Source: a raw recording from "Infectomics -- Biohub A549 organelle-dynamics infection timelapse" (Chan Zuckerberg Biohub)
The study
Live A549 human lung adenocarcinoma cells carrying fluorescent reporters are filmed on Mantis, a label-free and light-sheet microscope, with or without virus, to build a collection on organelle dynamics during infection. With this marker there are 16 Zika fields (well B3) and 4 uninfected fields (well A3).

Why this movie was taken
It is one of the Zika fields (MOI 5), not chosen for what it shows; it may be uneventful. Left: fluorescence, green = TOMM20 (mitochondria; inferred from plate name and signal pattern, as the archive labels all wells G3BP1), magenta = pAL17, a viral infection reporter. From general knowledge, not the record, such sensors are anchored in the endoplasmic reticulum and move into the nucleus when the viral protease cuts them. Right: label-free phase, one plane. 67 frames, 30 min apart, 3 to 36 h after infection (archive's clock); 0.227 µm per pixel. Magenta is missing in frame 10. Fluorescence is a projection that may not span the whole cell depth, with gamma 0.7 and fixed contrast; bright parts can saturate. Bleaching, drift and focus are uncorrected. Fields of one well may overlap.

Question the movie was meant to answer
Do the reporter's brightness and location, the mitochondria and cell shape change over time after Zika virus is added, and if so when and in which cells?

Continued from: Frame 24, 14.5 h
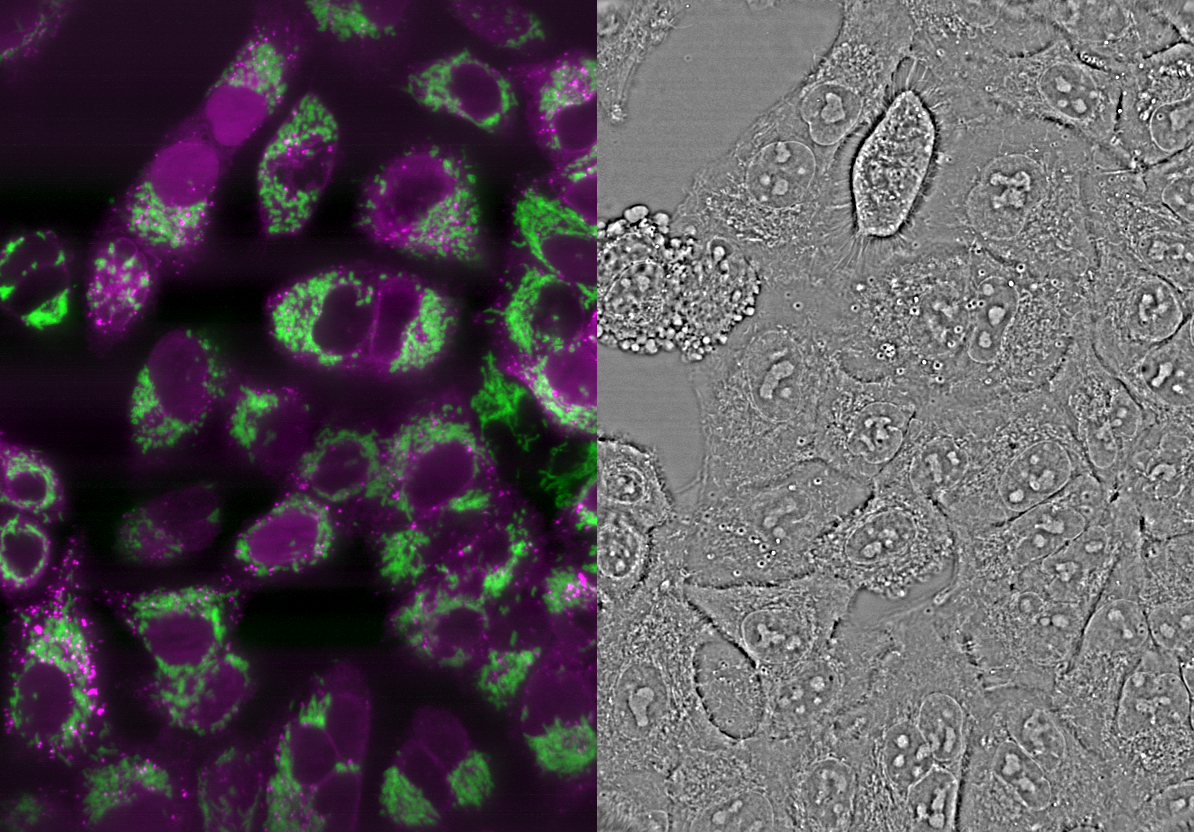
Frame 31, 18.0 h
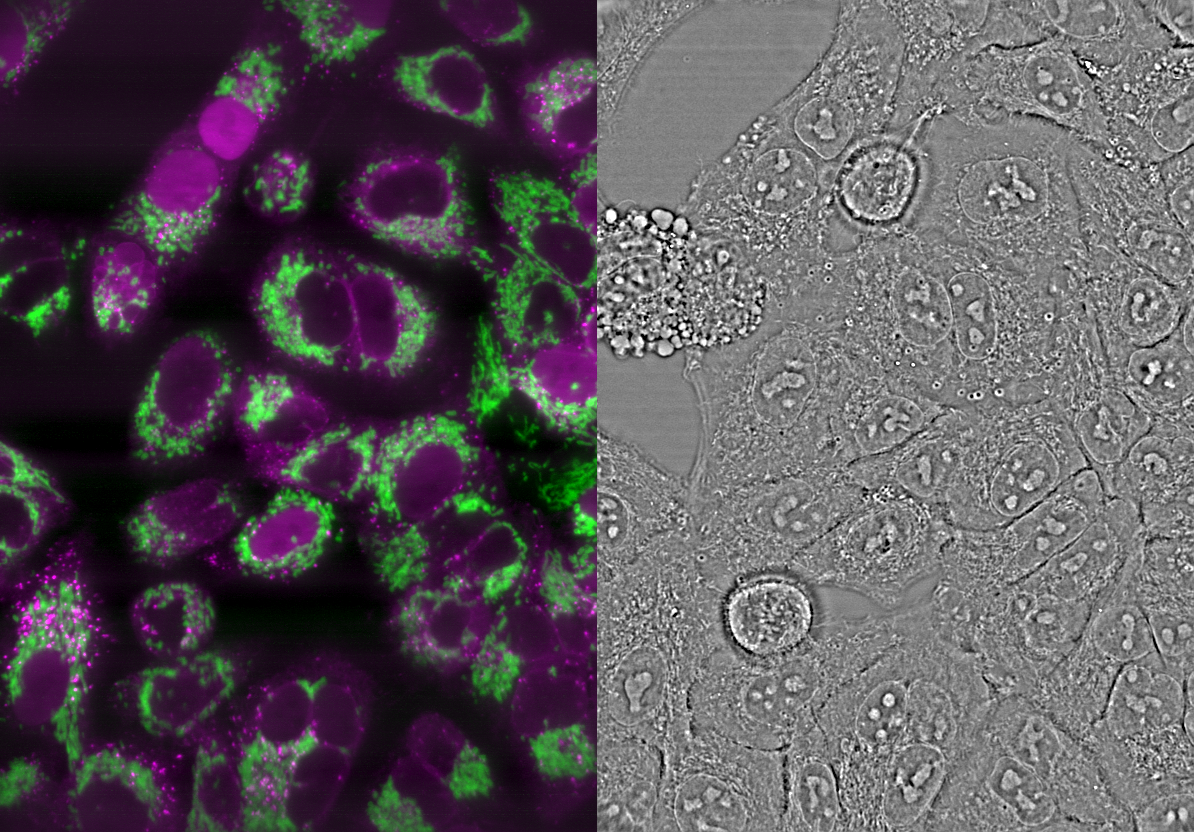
At least four cells now look probably infected, because pAL17 is accumulating in their nuclei while neighbouring nuclei stay dim. The elongated pair and the blebbed cell beside the gap hold their smooth signal throughout, and by 18 h the gap cell's nucleus is about twice as bright as at 12 h. A reporter-rich cell at the opposite edge joins them, its nucleus standing out from about 16 h. The two nuclei of the droplet-rich patch stay dark or darken, so a shared focus shift explains this poorly. Protease release followed by nuclear import is the likelier cause; simply making more reporter fits less well, because the surrounding cytoplasm does not brighten. In the compact edge cell, the lobes that pAL17 had only outlined also begin to fill smoothly by 17 to 18 h.

Mitochondria in these cells remain rods around the nucleus, and the gap cell even smooths by 18 h, so any cleavage precedes obvious damage.

The retracting cell is a sphere by 15 h but still undivided at 18 h, suggesting delayed mitosis. A lower cell rounds within an hour, TOMM20 and pAL17 ringing a dark centre, probably entering mitosis. The compact edge cell and its neighbour remain densely blebbed, supporting lasting stress.

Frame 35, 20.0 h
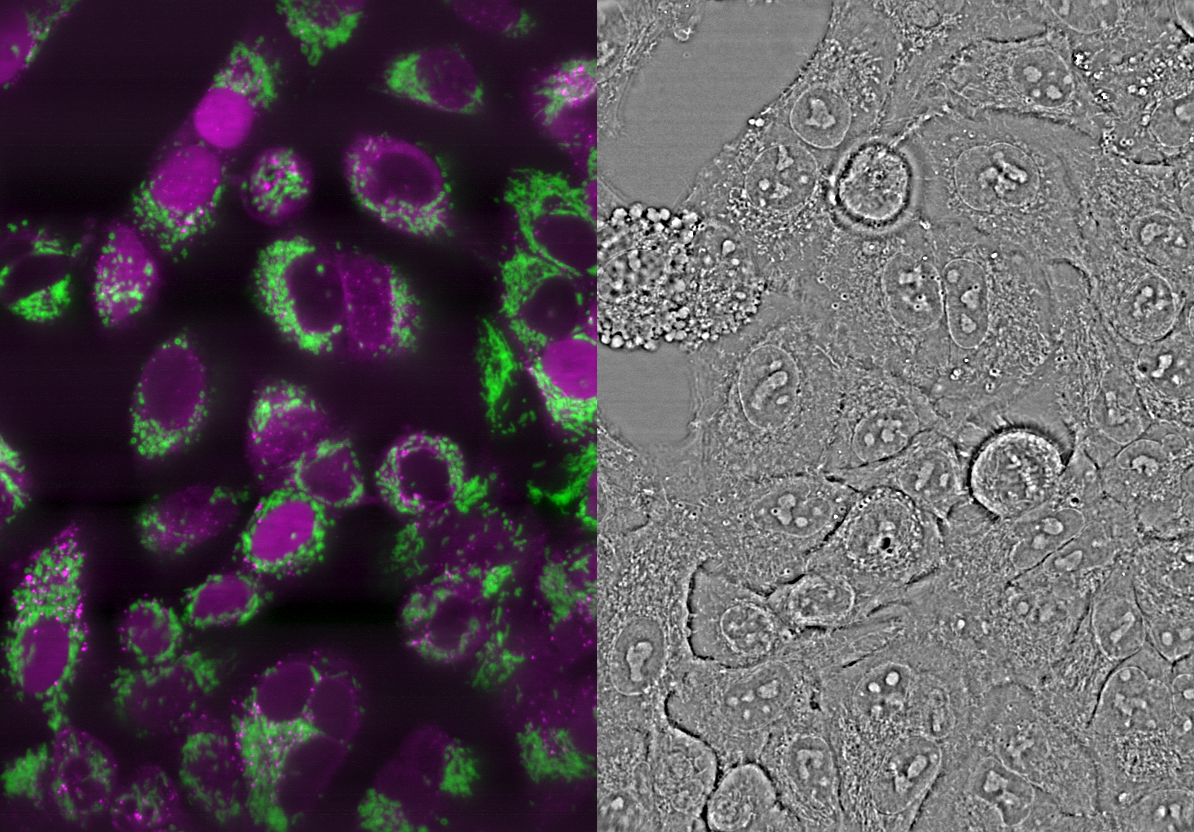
Infected-well cells keep dividing while nuclear reporter spreads to more cells. The lower sphere divides by 18.5 h, and its daughters respread by 19.5 to 20 h with TOMM20 rings around rebuilt nuclei. Both daughter nuclei carry pAL17, the right one more strongly, but they need following to separate cleavage from post-mitotic redistribution.

The probable infected cells keep brightening, with perinuclear mitochondria, and the compact edge cell's nuclear lobes are now filled. The tall, puncta-rich cell at the opposite side joins them: its nucleus, level from 3 to 18 h, rises slightly by 19 h while mitochondria are still sharp, and is over half again as bright at 20 h. Mitochondria dim across the sheet at 19.5 h, so focus may add to the last step, but reporter release is now likelier.

Right of the gap cell, another cell pulls in by 19.5 h and is a sphere by 20 h, its faint nuclear haze replaced by a dark centre ringed by mitochondria, as expected if mitosis disperses nuclear reporter. By contrast, the sphere formed by 15 h remains undivided after five hours, pointing to mitotic arrest or stress, not necessarily viral. The compact edge pair stays blebbed.

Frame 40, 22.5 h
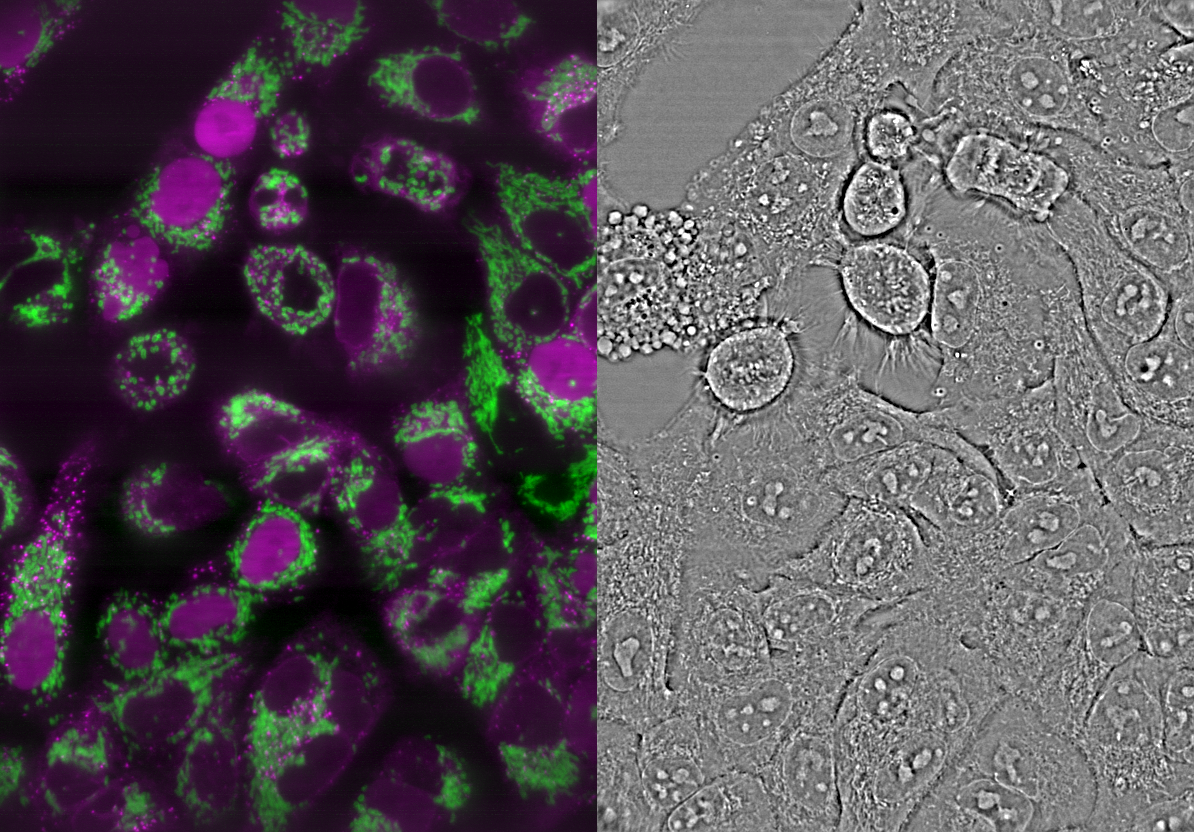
A wave of mitosis passes through cells with little nuclear reporter, while the probable infected cells stay flat and keep bright pAL17 nuclei. The sphere beside the gap cell shows a metaphase-like band at 20.5 h, divides by 21 h and has flattened daughters by 21.5 h; one of them nearly doubles its nuclear pAL17 by 22.5 h while its sister lags. Three more cells round between 22 and 22.5 h. One, barrel-shaped with two separated bands at 22.5 h, is probably in anaphase. In the other two, TOMM20 breaks into scattered short pieces around a dark centre, as expected from mitotic fission. One of these is the left half of the droplet-rich patch: it rounds alone and leaves a flat, nucleated neighbour behind, so that patch was two cells, not one with two nuclei.

The long-arrested sphere contorts at 22 h and becomes two unequal bodies, both holding mitochondria: uneven cytokinesis after delay, or death.

The tall, puncta-rich cell keeps its nuclear signal even as mitochondria sharpen again, which strengthens reporter release there. The right-hand lower daughter also stays bright, making it another candidate.

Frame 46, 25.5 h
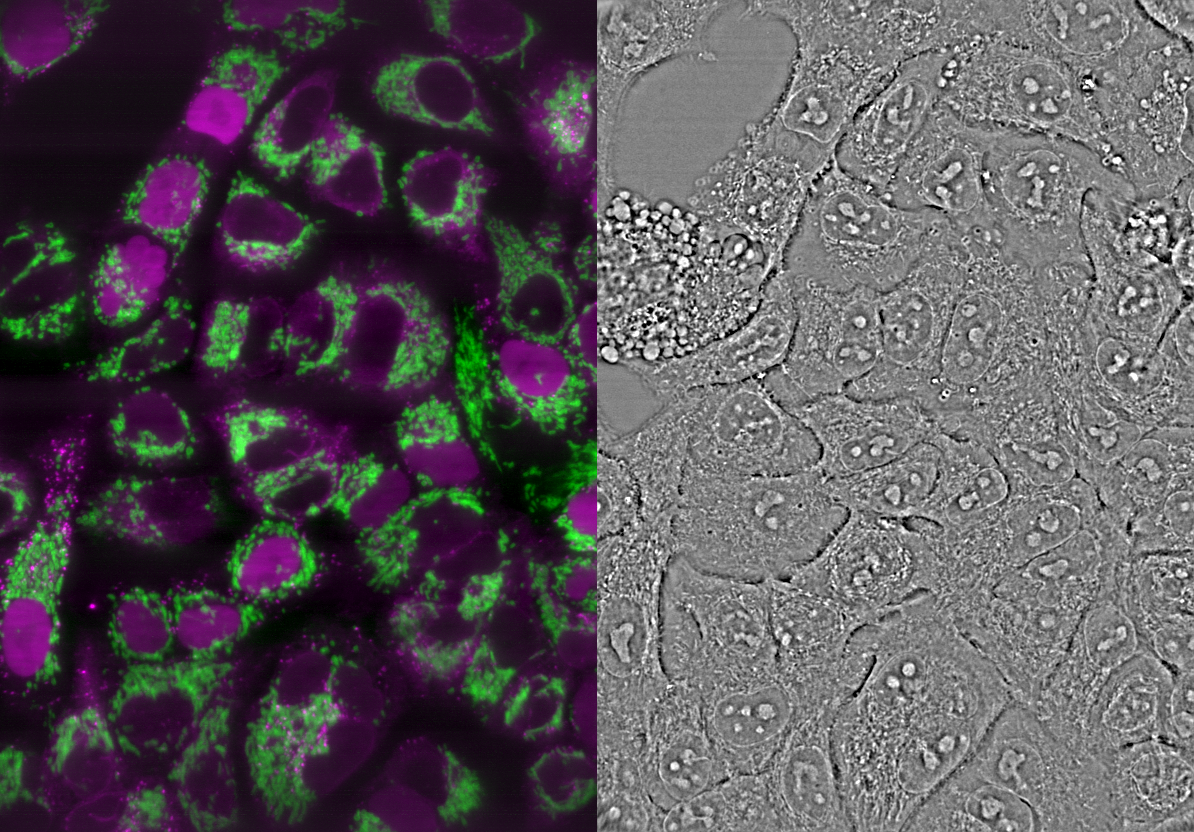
The mitotic wave resolves into intact daughters, while nuclear reporter continues to spread among flat cells. The barrel-shaped cell splits by 23 h and the two spheres by 23.5 h; most daughters flatten within another hour or so. A lower edge cell runs through rounding, division and respreading between 24 and 25.5 h. Both unequal bodies from the arrested sphere also rebuild nuclei and spread, so I was wrong to keep death open: it was delayed but viable division.

In these daughters, TOMM20 goes from scattered pieces to rods and threads beside the nucleus, as expected when mitotic fission reverses. Their nuclei regain only faint pAL17, so re-forming a nucleus does not by itself give the strong signal. By contrast, the right-hand lower daughter holds its bright nucleus, and the daughters of the 21 h division diverge: one stays well above its starting level and the other rises only slightly. That favours reporter release, in sisters that began with similar reporter, over post-mitotic redistribution.

The compact edge cell keeps the bright, lobed nuclear pAL17 it has carried for several hours, with stress a possible confounder. It and its neighbour now flatten somewhat but remain vesiculated. At the opposite edge, another cell starts blebbing at 25.5 h, cause unclear.

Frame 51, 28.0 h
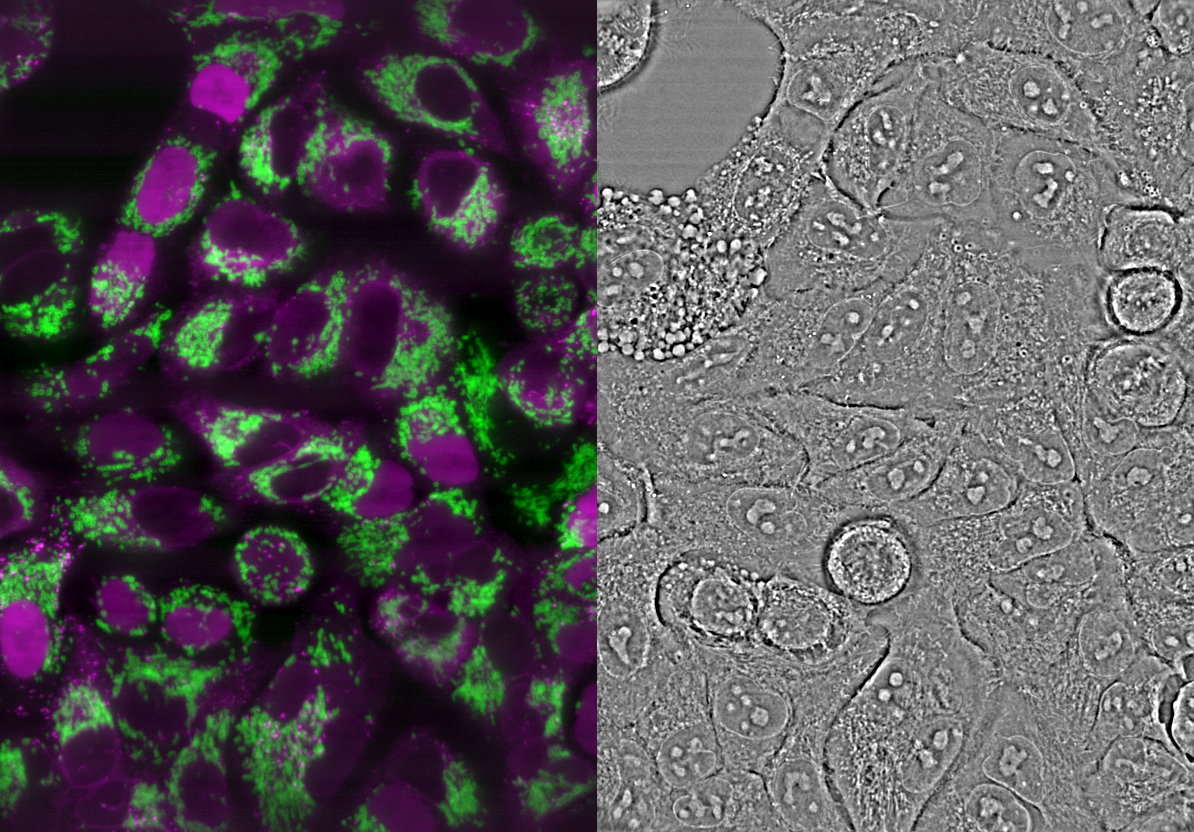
Cells among the first to fill their nuclei with pAL17 now round up, so nuclear reporter does not mean leaving the cell cycle. The lower reporter-bright cell, which is the cell beside the central gap that began brightening at 13 h, contracts from 26.5 h and is a sphere by 27.5 h. The reporter-rich cell at the opposite edge, bright since about 16 h, loses its nuclear signal abruptly by 27 h and rounds. In both, pAL17 becomes dim and punctate while TOMM20 scatters into short pieces, as expected when nuclear-envelope breakdown disperses soluble reporter and mitochondria fragment. A third, by the upper gap, behaves similarly but is cut off. None has visibly divided. Rapid nuclear refilling in daughters would support already-cleaved reporter.

The adjoining lower daughters retract and bleb from 26.5 h but keep nuclei and nuclear pAL17: contraction or stress, not mitosis. Beside the opposite-edge cell, two reporter-poor cells contract, and one stays spherical with scattered mitochondria, probably mitotic. Away from mitosis, the daughters of the 21 h division both carry distinct nuclear pAL17 by 28 h.

The elongated pair and other bright-nucleus cells remain flat. The blebbed edge cell spreads further, exposing its nucleus, which argues against imminent death.

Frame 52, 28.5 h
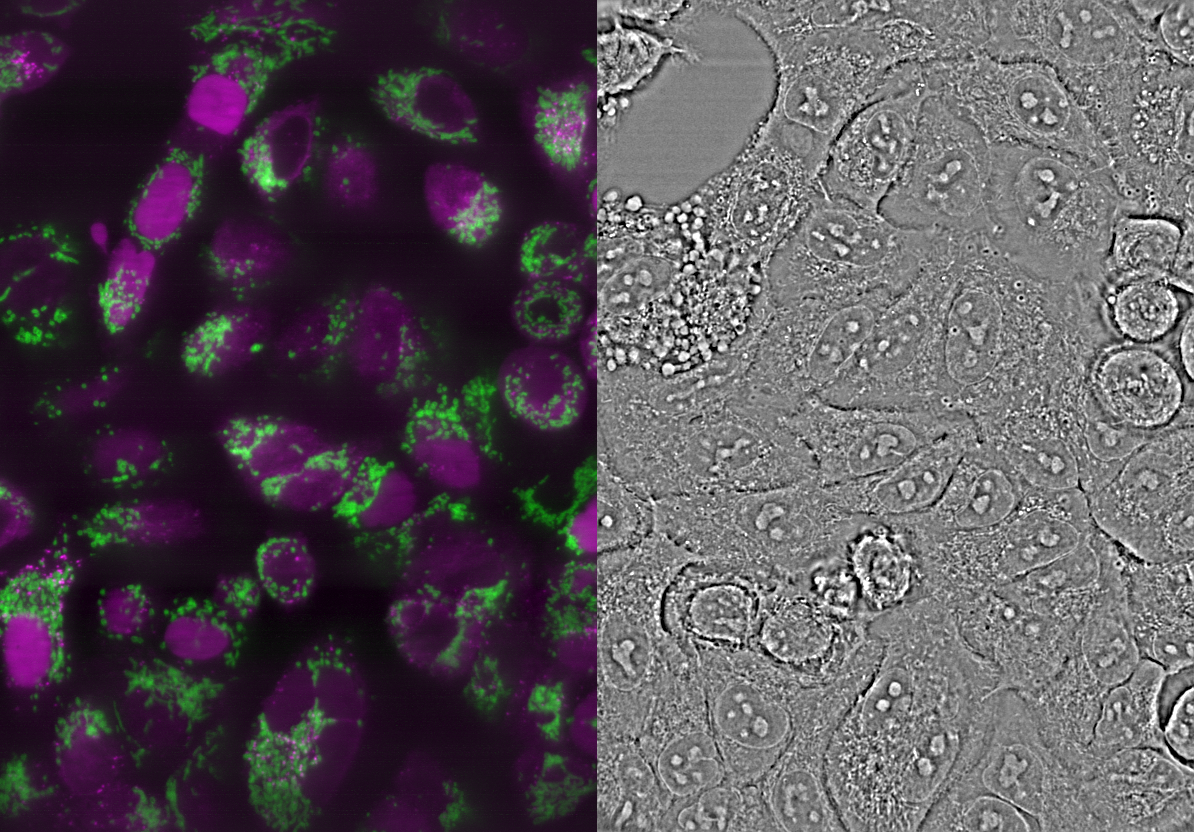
Two reporter-bright mitoses enter division. The gap cell's sphere becomes two unequal, strongly blebbed bodies, each holding TOMM20; the larger keeps a mitochondrial ring around diffuse pAL17. Respreading with rebuilt nuclei would confirm division, but fragmentation would mean death. Across the upper gap, the cut-off sphere also becomes two angular bodies drawn out on spiky fibres, probably its daughters starting to spread. At the opposite edge, the reporter-bright cell has finished rounding: its mitochondria ring the periphery around diffuse pAL17, beside a reporter-poor sphere still undivided. The lower pair keeps its nuclei and nuclear pAL17, and still does not look mitotic.

At the blebbed edge, the compact cell, whose nucleus was already lobed, gains a pAL17-filled teardrop beside it. It could be a cytoplasmic bleb filled with soluble reporter or a nuclear herniation; the crowded blebs there prevent a choice.

Many formerly dark nuclei gain pAL17 haze just as mitochondria thin in the same cells, so a focus shift is likelier than sudden cleavage. The long-standing bright nuclei remain the stronger evidence.

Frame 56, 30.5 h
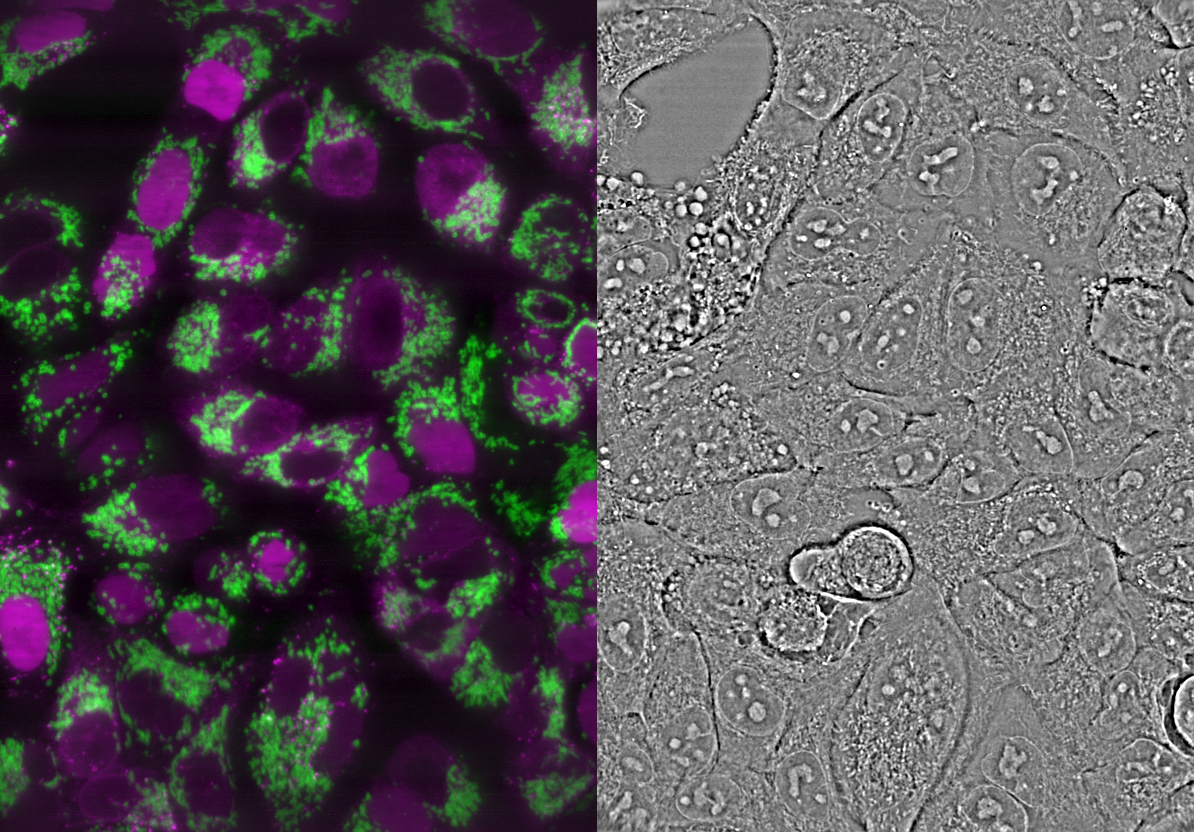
The reporter returns to nuclei as mitosis ends. The opposite-edge cell, which lost its nuclear pAL17 by 27 h, collapses into irregular, re-spreading bodies by 29.5 h, and by 30.5 h one TOMM20-ringed nucleus there is brightly filled while a smaller sister body shows a fainter one. Next to them, the reporter-poor sphere divides between 29.5 and 30 h and its daughters' nuclei stay dark, so re-forming a nucleus is not enough. This supports already-cleaved, soluble reporter being re-imported, without showing that it was cut by protease. Another bright nucleus in the cluster belongs to a neighbour.

The gap cell's bodies stop blebbing by 29 h, and pAL17 condenses into a compact core in the larger one at 29.5 to 30.5 h, suggesting a rebuilt nucleus. The smaller body holds mitochondria but no evident nucleus yet, so division may have been unequal. Of the adjoining lower pair, one flattens while the other stays contracted. Across the upper gap, the new daughters spread flat.

At the blebbed edge, cells lose many vesicles and spread into the gap. The pAL17 teardrop vanishes by 29 h, favouring a transient bleb over lasting herniation. Mitochondria sharpen as many hazy nuclei darken again, supporting the focus explanation.

